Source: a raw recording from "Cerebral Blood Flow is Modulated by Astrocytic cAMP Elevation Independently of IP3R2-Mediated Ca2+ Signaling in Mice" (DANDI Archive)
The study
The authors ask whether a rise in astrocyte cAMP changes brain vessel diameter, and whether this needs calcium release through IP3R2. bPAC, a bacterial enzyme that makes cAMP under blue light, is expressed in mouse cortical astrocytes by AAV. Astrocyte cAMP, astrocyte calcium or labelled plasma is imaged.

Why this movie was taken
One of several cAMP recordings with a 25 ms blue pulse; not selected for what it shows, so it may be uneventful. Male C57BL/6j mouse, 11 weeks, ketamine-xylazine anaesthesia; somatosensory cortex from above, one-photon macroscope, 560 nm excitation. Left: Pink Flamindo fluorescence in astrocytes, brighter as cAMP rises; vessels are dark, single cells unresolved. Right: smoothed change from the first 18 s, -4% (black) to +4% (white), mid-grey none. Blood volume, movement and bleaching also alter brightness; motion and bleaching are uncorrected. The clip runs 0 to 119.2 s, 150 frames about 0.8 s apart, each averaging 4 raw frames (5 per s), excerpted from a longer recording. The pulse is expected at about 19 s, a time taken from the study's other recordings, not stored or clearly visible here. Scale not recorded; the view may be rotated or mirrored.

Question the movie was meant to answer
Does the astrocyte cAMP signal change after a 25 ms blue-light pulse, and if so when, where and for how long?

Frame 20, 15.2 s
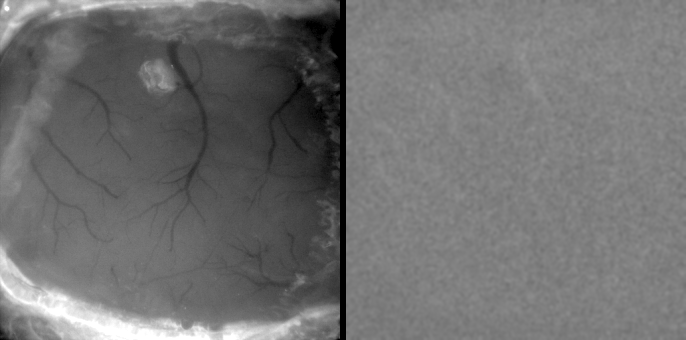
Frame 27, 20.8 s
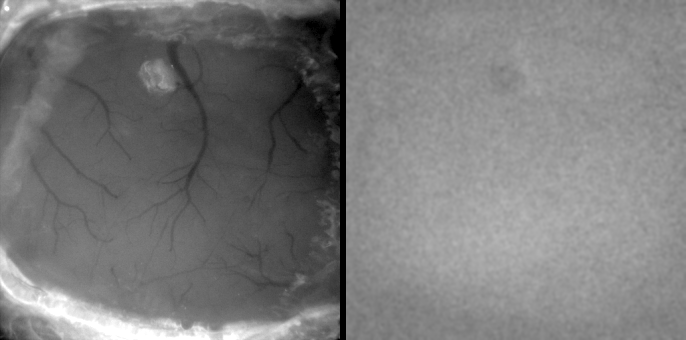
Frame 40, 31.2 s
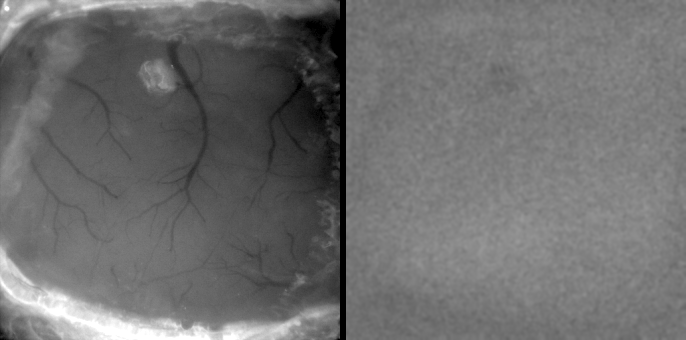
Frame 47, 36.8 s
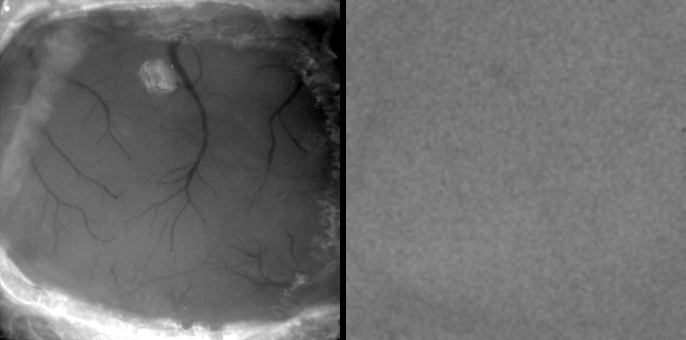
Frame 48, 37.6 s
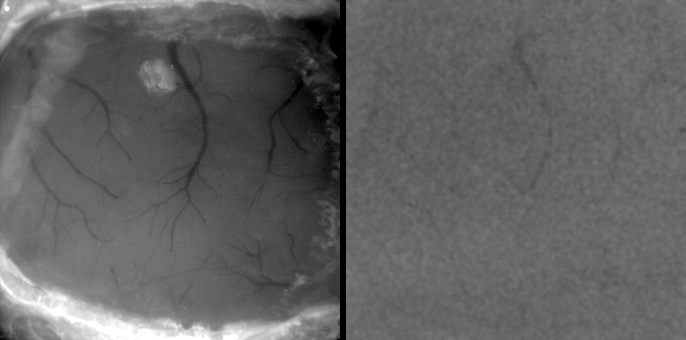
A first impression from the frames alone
One small, slow astrocyte cAMP-like transient at the expected blue-pulse time. Seen and noted: Pink Flamindo in the cortex rises relative to the bright patch and window margin from about 19.2 s. It peaks a little over 1% at 23 to 25 s, halves by about 32 to 33 s and is lost in noise by about 44 to 48 s. Known: lit bPAC outlasts a short flash, and phosphodiesterases then clear the cAMP. Inference: the climb over several seconds and the slow fall fit enzymatic cAMP build-up and clearance better than pulse light entering the image or an instant fluorophore switch. The pulse time is inferred, blood is uncorrected and there is no bPAC-free control, so the cause is probable only.

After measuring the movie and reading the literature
Blue flash briefly brightens astrocyte cAMP sensor
About when a 25-millisecond blue flash was expected, the astrocyte cAMP sensor across a mouse's cortex brightened by just over 1% within about five seconds and faded over about fifteen to twenty more, and four further recordings showed a similar rise, as expected from a light-driven cAMP-making enzyme, although no enzyme-free control was available.

Missing first: no mouse with the sensor but no bPAC, no trial without a pulse, no blood channel and no stored pulse time. The cause therefore remains an inference. The brightening itself does not.

Astrocytes carrying bPAC should make cAMP for seconds after a blue flash. In this movie a fixed area of far cortex, compared with the image border, brightens by about 1.4% from 19.2 s, peaks at 24 s, halves by 31 s and meets the noise at about 38 s, with perhaps a trace to 48 s. Other references give 1.2-1.3%. The step is eight times the largest placebo step, and three baselines agree. Frame averaging blurs time by 0.8 s and cannot create it.

A similar rise occurs in 5 of 5 Pink Flamindo recordings from four subject ids. Four agree on an onset of 19.2-19.3 s; rec_16129964 rises on top of strong dimming and its timing depends on the baseline. The shared time is the best evidence for a timed stimulus.

The stated place is right for this movie, but it does not follow the vessels: the peak stays in one part of the camera field in 5 of 5. Maps match better unflipped in 8 of 10 pairs; two pairs involving rec_16129964 do not. The light spot, window and expression are likely reasons, not separated here.

A climb of several seconds fits better than an instant jump in 5 of 5. R-GECO1, built on the same parent protein as Pink Flamindo, loses its photoactivation within about a second, and blue light alone barely raised Pink Flamindo in HeLa cells. Adding such a fast component helped in 1 of 15 fits, but the data leave room for a small one. Known light-evoked dilation should darken tissue; large-vessel width showed no detectable constriction in 2 of 2 movies measured, though small vessels were not tested. After 50 ms flashes bPAC currents in neurons peaked at 1.2 s and then halved in 10 s; the slower peak here is a mild mismatch, for which sensor and cell type may account.

bPAC-made cAMP is about 82% likely as the main contributor; sensor photophysics and blood are the chief alternatives. Clearance by phosphodiesterase is established biology, untested here.

This is the experiment's intended readout. The paper could not be found or read, but its title presupposes the rise, and the nearest opened paper showed bPAC with Pink Flamindo in 2017. Sound, repeated and ordinary.

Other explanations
1. Blue-light photoactivation of the mApple-derived sensor (about 8% as the main cause). FOR: Pink Flamindo is built on mApple; mApple-based R-GECO1 changes brightness reversibly after 488 nm light. AGAINST: R-GECO1's change starts at once and decays in about 0.6-1 s, and blue light alone did little to Pink Flamindo in HeLa cells. Tested: adding a component of about 1 s lifetime improved the fit in 1 of 15 fits only (rec_16129961, one baseline, delta AIC 2.4), but best-fit fast components of 0.05-0.6% were allowed, so a minor one is not excluded. Pink Flamindo's own photoswitching time in tissue is unknown to me from the passages read.
2. Blood volume (about 8% as the main cause). Less blood would brighten tissue. FOR: uncorrected; light alone alters vessels (PMC5290324). AGAINST: that effect is dilation, which should darken tissue. Large-vessel width in the main movie changed -0.8% at 19-24 s and -0.2% at 24-32 s (pre SD 0.96%), and +0.3% and +0.6% in rec_16129963 (SD 0.73%): no detectable constriction in 2 of 2, but small changes or capillaries would be missed and the vessel lies outside the strongest zone. Vessels darken 0.1-0.2% against flanks in 3 of 4 movies, which flank brightening alone could cause.
3. Pulse light leaking into the camera (under 1%): 25 ms cannot brighten for about 20 s.
4. Lamp drift, motion or bleaching (under 2%): references do not share it, no shift, bleaching lowers brightness.

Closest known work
Nearest: PMC5544736 (opened passages), the sensor's first paper. Same: blue-light bPAC raises Pink Flamindo signal, amplitude and duration follow light duration; the sensor also works in cortical astrocytes in vivo with forskolin/IBMX (+55.5%). Differs: bPAC test in HeLa cells; in vivo imaging two-photon, without bPAC. What is left: the two combined in living mouse astrocytes over a wide field, which is the source study's own design.
PMC8522238 (opened passages): 50 ms flash, bPAC, neurons; current peaks at 1.2 s and then halves in 10 s. Same enzyme; differs in cell, readout and faster peak.
PMC6981284 (opened passages): Pink Flamindo in mouse cortical astrocytes in vivo; cAMP raised by stimulating noradrenaline axons for over 10 s (106.7-115% of baseline). Differs: natural receptors, two-photon, no bPAC.
PMC3586699 (opened passages): R-GECO1 photoactivation, the artefact rival.
PMC5290324 (opened passages): light alone dilates vessels, the blood rival.
PMC12554215 (abstract only): DdPAC, a red-light cyclase, in cortical astrocytes; different enzyme and outcome.

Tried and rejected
First 'patch' region missed the patch; replaced. Regions chosen by response are partly circular; repeated with fixed regions, with similar results in 4 of 5. Vessel-tied location: not supported, as the peak keeps its camera position in 5 of 5. Map correlation in camera coordinates beats the best flip or quarter-turn in 8 of 10 pairs; main and rec_16129963 against rec_16129964 go the other way (0.65 v 0.72, 0.62 v 0.66). An outward wave: no consistent delay with response strength, and early and late maps correlate at 0.90-0.99 in 5 of 5. Vessel-to-flank ratio as a dilation test: confounded, and swamped by rhythmic swings in the main movie. Separate rise and decay constants: poorly determined (amplitude at its bound in 2 of 5).

